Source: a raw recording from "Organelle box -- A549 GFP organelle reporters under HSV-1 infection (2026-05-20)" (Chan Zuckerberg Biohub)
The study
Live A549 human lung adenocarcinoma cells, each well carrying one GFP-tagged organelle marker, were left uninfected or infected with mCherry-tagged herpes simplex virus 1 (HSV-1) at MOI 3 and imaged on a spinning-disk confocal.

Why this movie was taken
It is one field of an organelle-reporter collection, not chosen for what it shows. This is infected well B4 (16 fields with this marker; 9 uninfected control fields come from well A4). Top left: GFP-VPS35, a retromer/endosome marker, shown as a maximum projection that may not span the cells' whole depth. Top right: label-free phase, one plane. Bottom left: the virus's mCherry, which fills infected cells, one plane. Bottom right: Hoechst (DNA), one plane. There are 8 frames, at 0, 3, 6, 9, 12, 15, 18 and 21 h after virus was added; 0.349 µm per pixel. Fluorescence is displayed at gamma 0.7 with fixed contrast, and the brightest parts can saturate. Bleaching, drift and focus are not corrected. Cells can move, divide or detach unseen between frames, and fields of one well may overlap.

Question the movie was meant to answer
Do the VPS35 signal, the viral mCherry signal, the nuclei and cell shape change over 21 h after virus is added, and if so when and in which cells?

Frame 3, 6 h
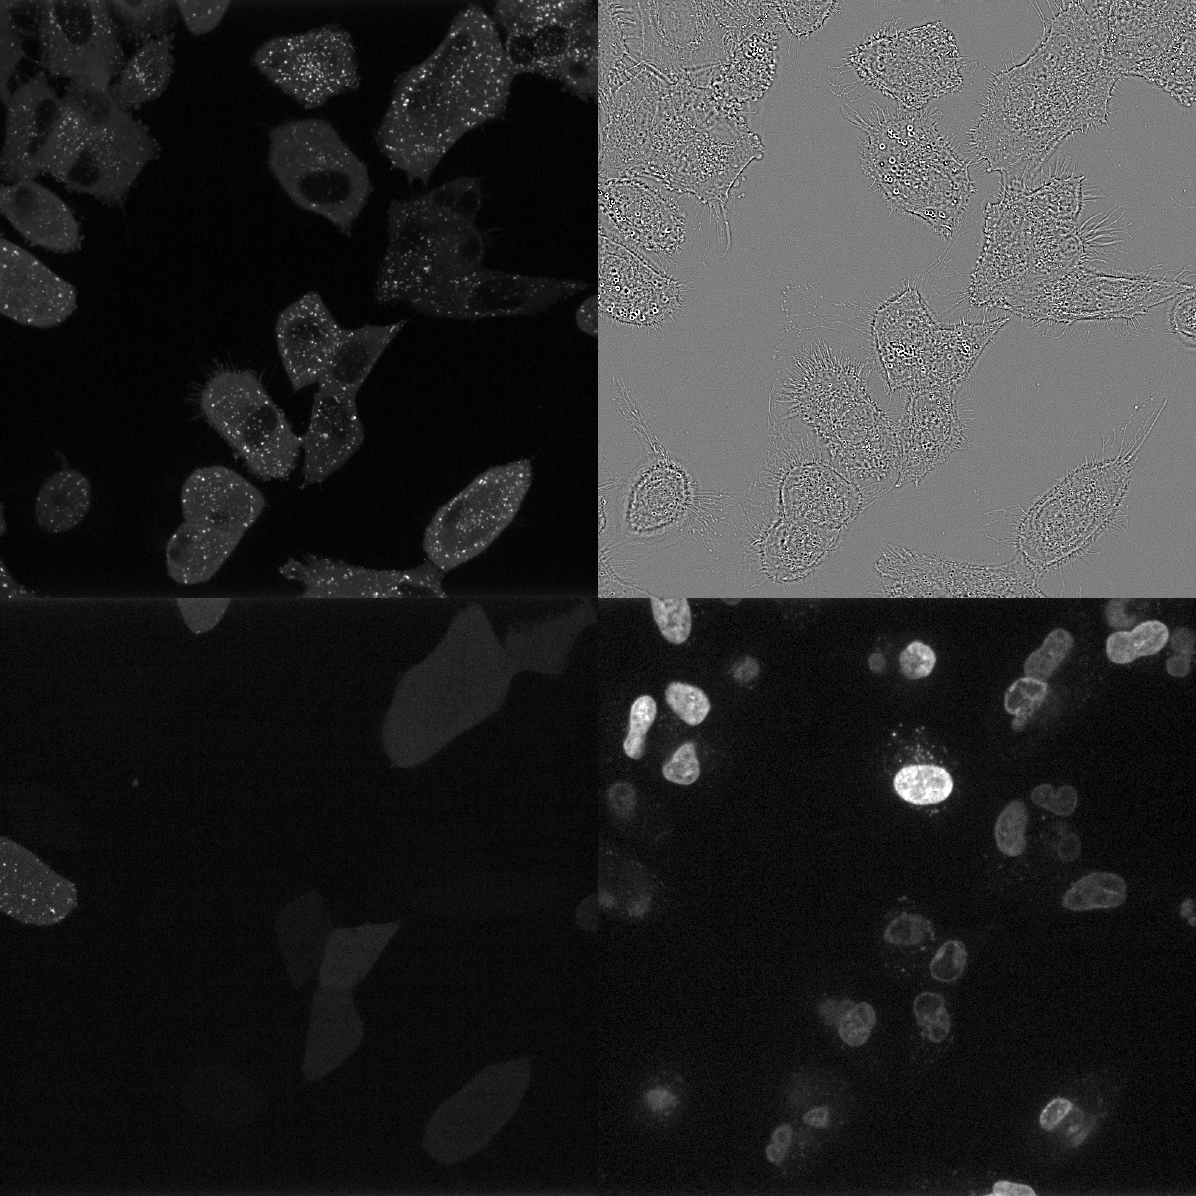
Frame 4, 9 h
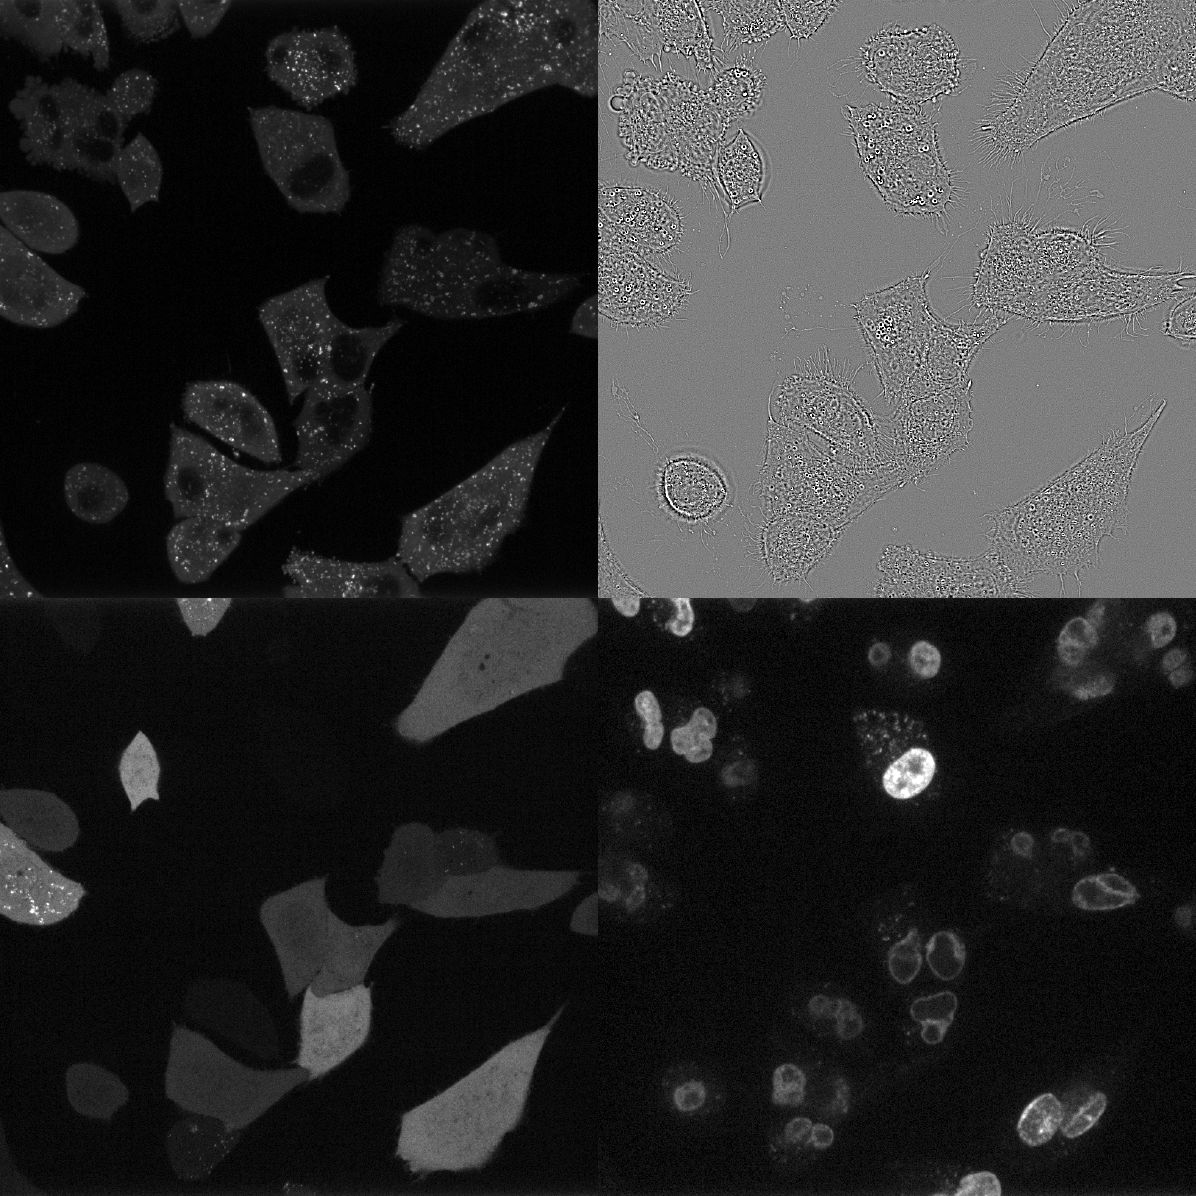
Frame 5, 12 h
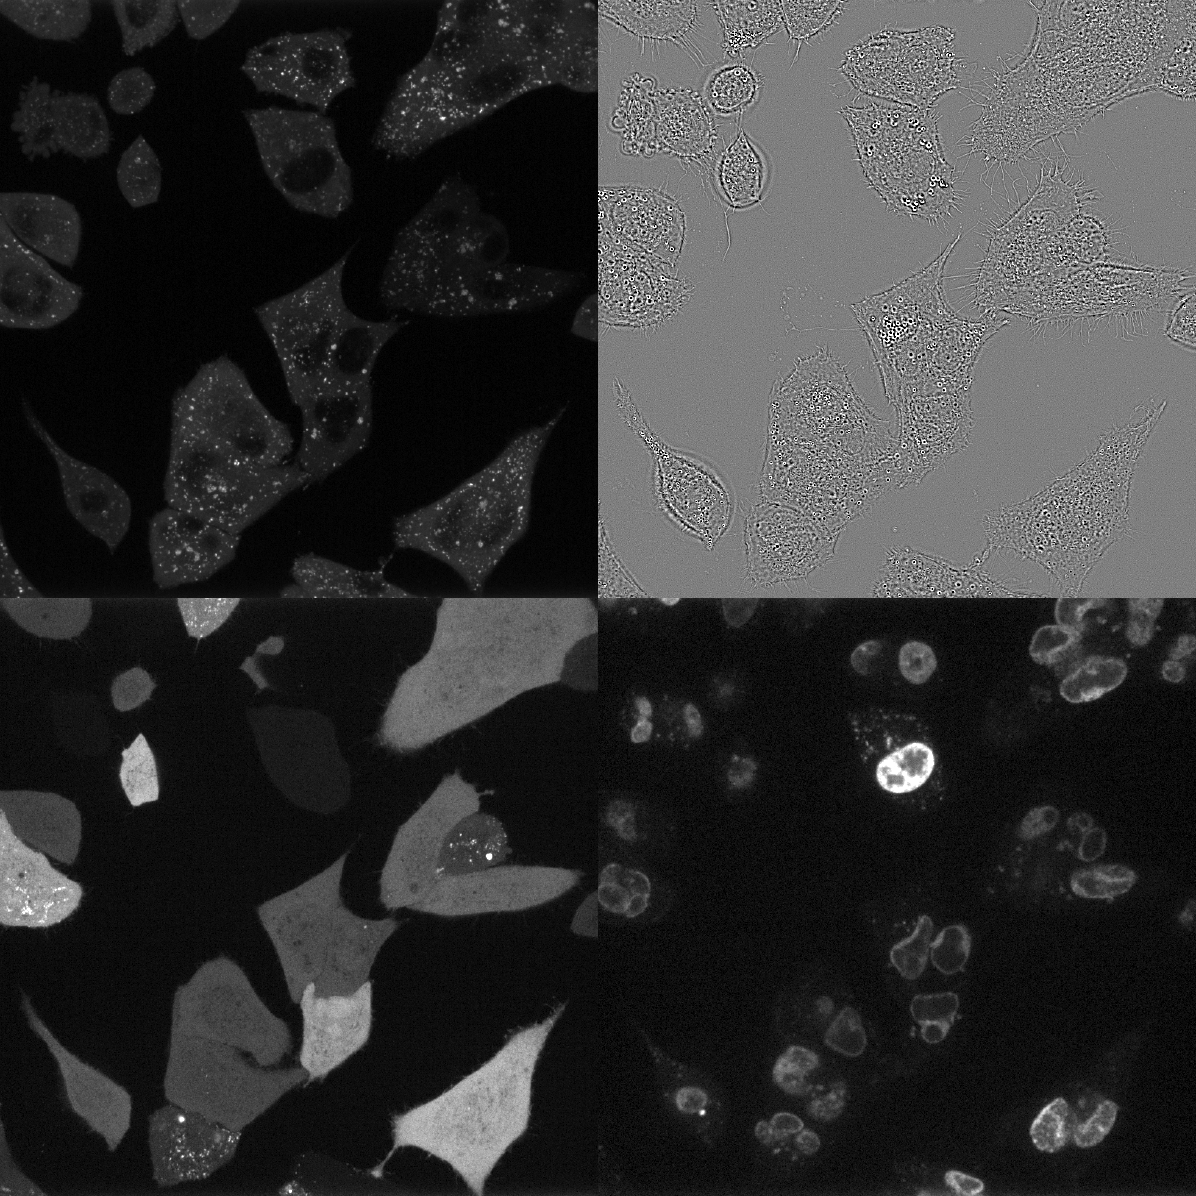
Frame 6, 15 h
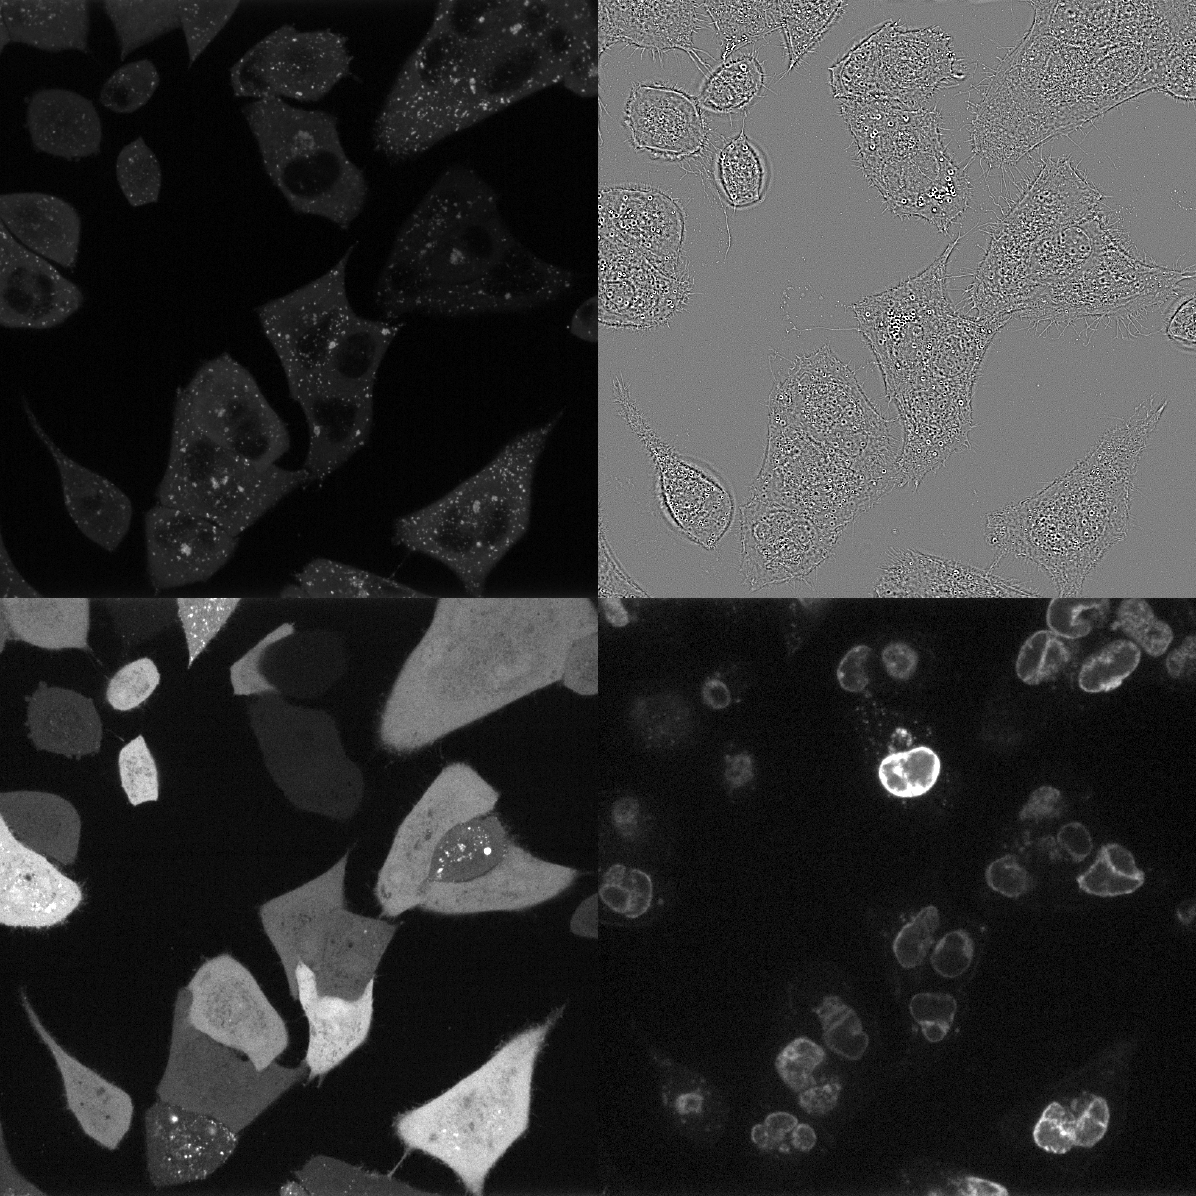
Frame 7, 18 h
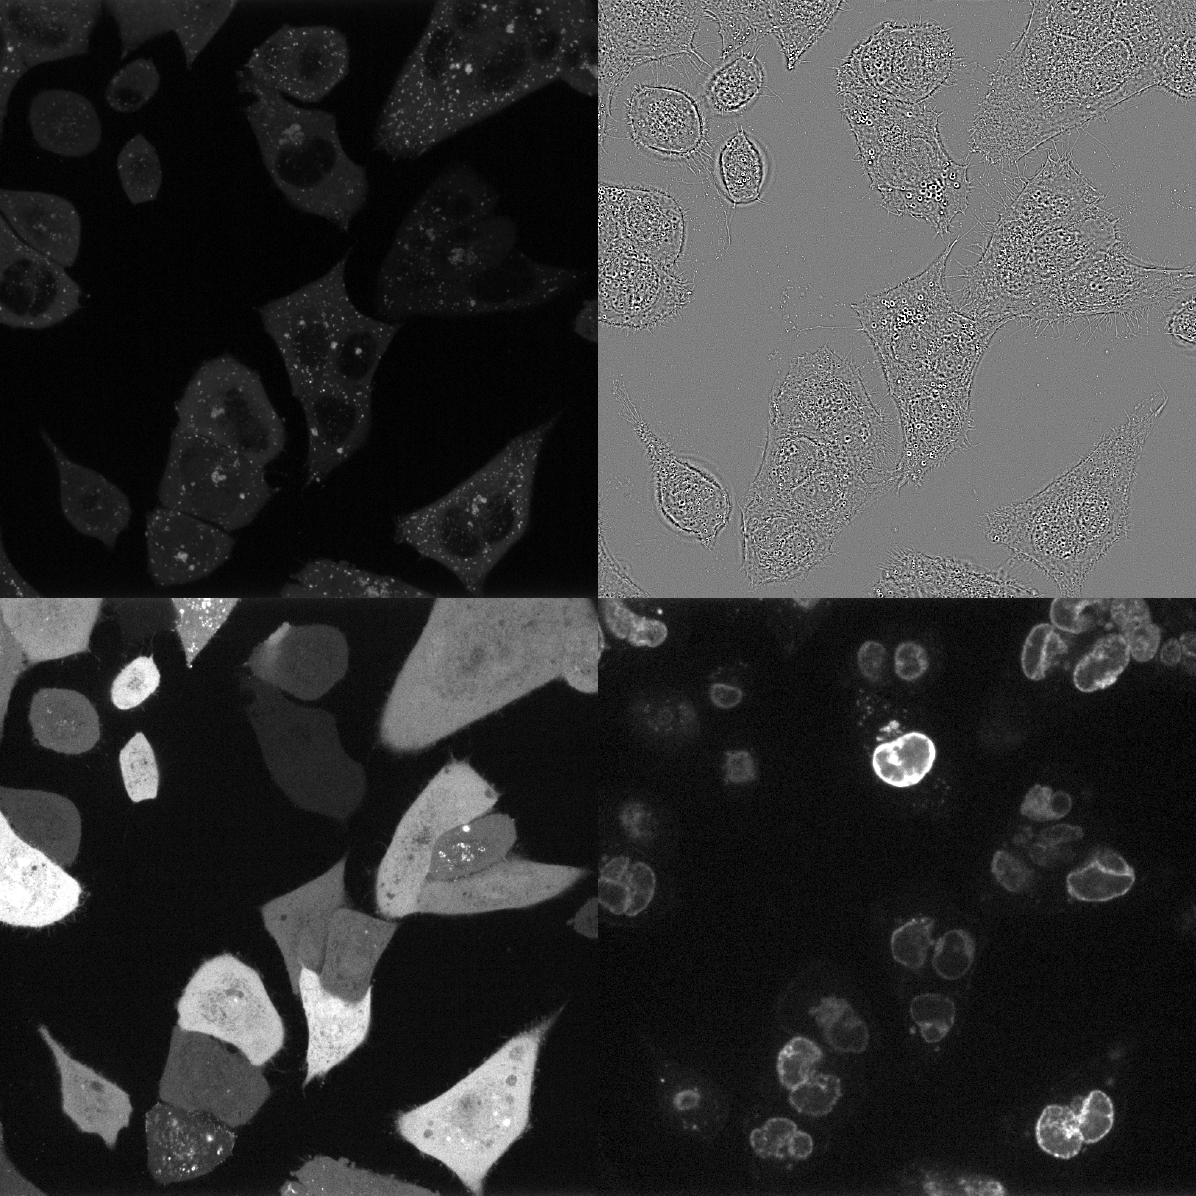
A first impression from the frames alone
Bright viral mCherry puncta appear in only a few cells, apparently independently of diffuse level. Seen: the left-edge cell already has puncta when first positive at 6 h and the top-edge cell has them by 9 h. The oval right-centre and bottom cluster cells develop large puncta by 12 h despite modest diffuse signal, while brighter neighbours such as the lower trio cell stay nearly smooth. Puncta coarsen, and the oval cell carries one outstandingly large body at 12-18 h before more ring-like groups at 21 h. Inference: the near all-or-none split suggests a distinct state, such as uptake of viral protein into acidic compartments where mCherry persists, autophagy, or local assembly sites. Presence at first detection hints that some puncta could come from uptake rather than late assembly.

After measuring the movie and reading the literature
Bright red viral specks in some infected cells
About a quarter of herpes-infected lung cells (21 of 81) held the virus's red marker in bright specks while some equally bright cells stayed smooth, and in about four cells the specks came before the cell itself turned red.

Herpes-infected A549 cells in this movie mostly fill evenly with the virus's mCherry, but 21 of 81 cells in four fields (6 of 24 here) also hold it in bright specks at 18 h.

What these cells would need cannot be tested here: no lysosome or autophagy marker was filmed with the specks, uptake was not blocked, and mCherry is a single plane. The cause is therefore inference.

What is seen is solid. At 9 h two punctate cells (diffuse 273 and 247; 21 and 6 specks) share an image with two smooth cells of the same brightness (281 and 250; none). The oval and bottom-cluster cells already carry 13 small specks each at 9 h, and the specks later enlarge and cluster. All three other infected fields show the pattern; two uninfected fields do not. All infected fields come from one well.

Could the imaging produce it? Projection cannot, because mCherry is not projected. Averaging and gamma cannot, because matched cells differ within one image. A single plane may hide specks in 'smooth' cells, and saturation hides them in the brightest: injected spots were poorly recovered there. So neither the all-or-none split nor full independence from brightness holds; the distribution has a continuous tail. Three-hour gaps could also hide a short diffuse phase.

The reader suggested uptake because the left-edge cell has specks when first positive. That example fails: it looks faintly and evenly positive at 3 h. I therefore searched all cell areas still dark. At 9 h they hold 27 specks in 104k pixels, against 6 in 857k of cell-free ground and 2 in 425k of uninfected cells. But the specks sit in only 3 of 25 patches, none of them in the main movie, plus one borderline cell. At 3 h there are almost none, so they are not inoculum. For these few cells I infer material acquired from infected surroundings; debris on the surface, or cytosolic mCherry below detection, is not excluded.

Against uptake as the general cause, punctate cells touch neighbours, or brighter neighbours, no more often than smooth ones, and most growth of specks accompanies the cell's own expression. VPS35 overlap was above control in 1 of 13 tests, though projection against plane makes that weak.

I favour endolysosomal mCherry of mixed origin at about 50 %. Its ingredients are known: mCherry persists in lysosomes, and vesicles from HSV-1-infected cells are endocytosed by naive cells. What remains new is modest: the subset pattern and a rare specks-first order. Finer time steps, mCherry stacks and the archive's LAMP1 well would decide it.

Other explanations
1. Autophagy or lysosomal turnover of the cell's own mCherry alone (about 25 %). For: most speck growth accompanies expression; contact is irrelevant; most punctate cells were already diffuse when first seen punctate. Against: specks at cytosol 1.5-4.6 above background in 3 dark patches, although cytosolic mCherry below detection, within a 3 h gap, cannot be excluded.

2. mCherry on a viral structural protein, marking assembly or trafficking sites (about 12 %). For: gC-mCherry spreads into cytoplasmic compartments (PMC7948757). Against: the record says mCherry fills the cell; most cells with strong signal lack specks. Construct not given.

3. Aggregates or condensates (about 8 %). For: bright coarsening bodies. Against: ring-like groups; no link to high concentration.

4. Debris or retraction residue on or under cells (about 3 % for the named cells; a real possibility for the specks-first cells, since surface and interior cannot be told apart in one plane). Against: 9 h cell-free ground had 6 specks in 857k px.

5. Noise, focus, bleed-through or autofluorescence (about 2 %). Against: matched cells differ in one image; controls blank.

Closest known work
Nearest: PMC5923088 (opened, passages read). Microvesicles from HSV-1-infected oligodendroglial cells are endocytosed by naive cells and can infect them. Same: material passes from infected to naive cells. Differs: purified vesicles, other cell types, no live specks-then-diffuse order in the passages read.

PMC3931630 (opened, passages read): mRFP/mCherry keeps fluorescing in lysosomes. Same: a reason for bright vesicular mCherry. Differs: no virus, no cell-to-cell split.

PMC7948757 (opened, passages read): HSV-1 eYFP-ICP0/gC-mCherry; gC compartments spread late and lysosomes gather near the nucleus. Differs: tagged glycoprotein, stage-dependent.

Openings seen only: PMC13399571 (mCherry enters autophagosomes and lysosomes in HeLa), PMC5742154 and PMC11915793 (L-particles, vesicles), PMC10374626 and PMC6570482 (HSV-1 cell-to-cell variability).

Left as new: the subset pattern in A549 and the rare specks-first order, neither found in my searches.

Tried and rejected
Went against my reading: contact with neighbours or brighter neighbours, no association; VPS35 overlap above controls in 1 of 13 tests (p<0.002) and DNA overlap in 1 of 13 (p=0.038), the rest not; injected spots poorly detected in bright cells; no specks-first patch among 8 in the main movie; specks-first example in the left-edge cell not supported.
Strict all-or-none split: rejected.
Inoculum specks: rejected, almost none at 3 h.
Global spot count: unsuitable, it counts texture of bright cells.
Segmentation mis-drew a few cells (one missed and one punctate cell cut with its neighbour in B_4_6; a sliver cell in the main field), so counts are approximate. Dark patches can hold more than one cell, so they are not cell counts.
An early ROI in B_4_13 missed the specks; the patch test found 3 at 6 h and 8 at 9 h.
Folder other6 was in the sandbox unopened by me and is not used. Folder other8 is A_4_8 as opened at a check.

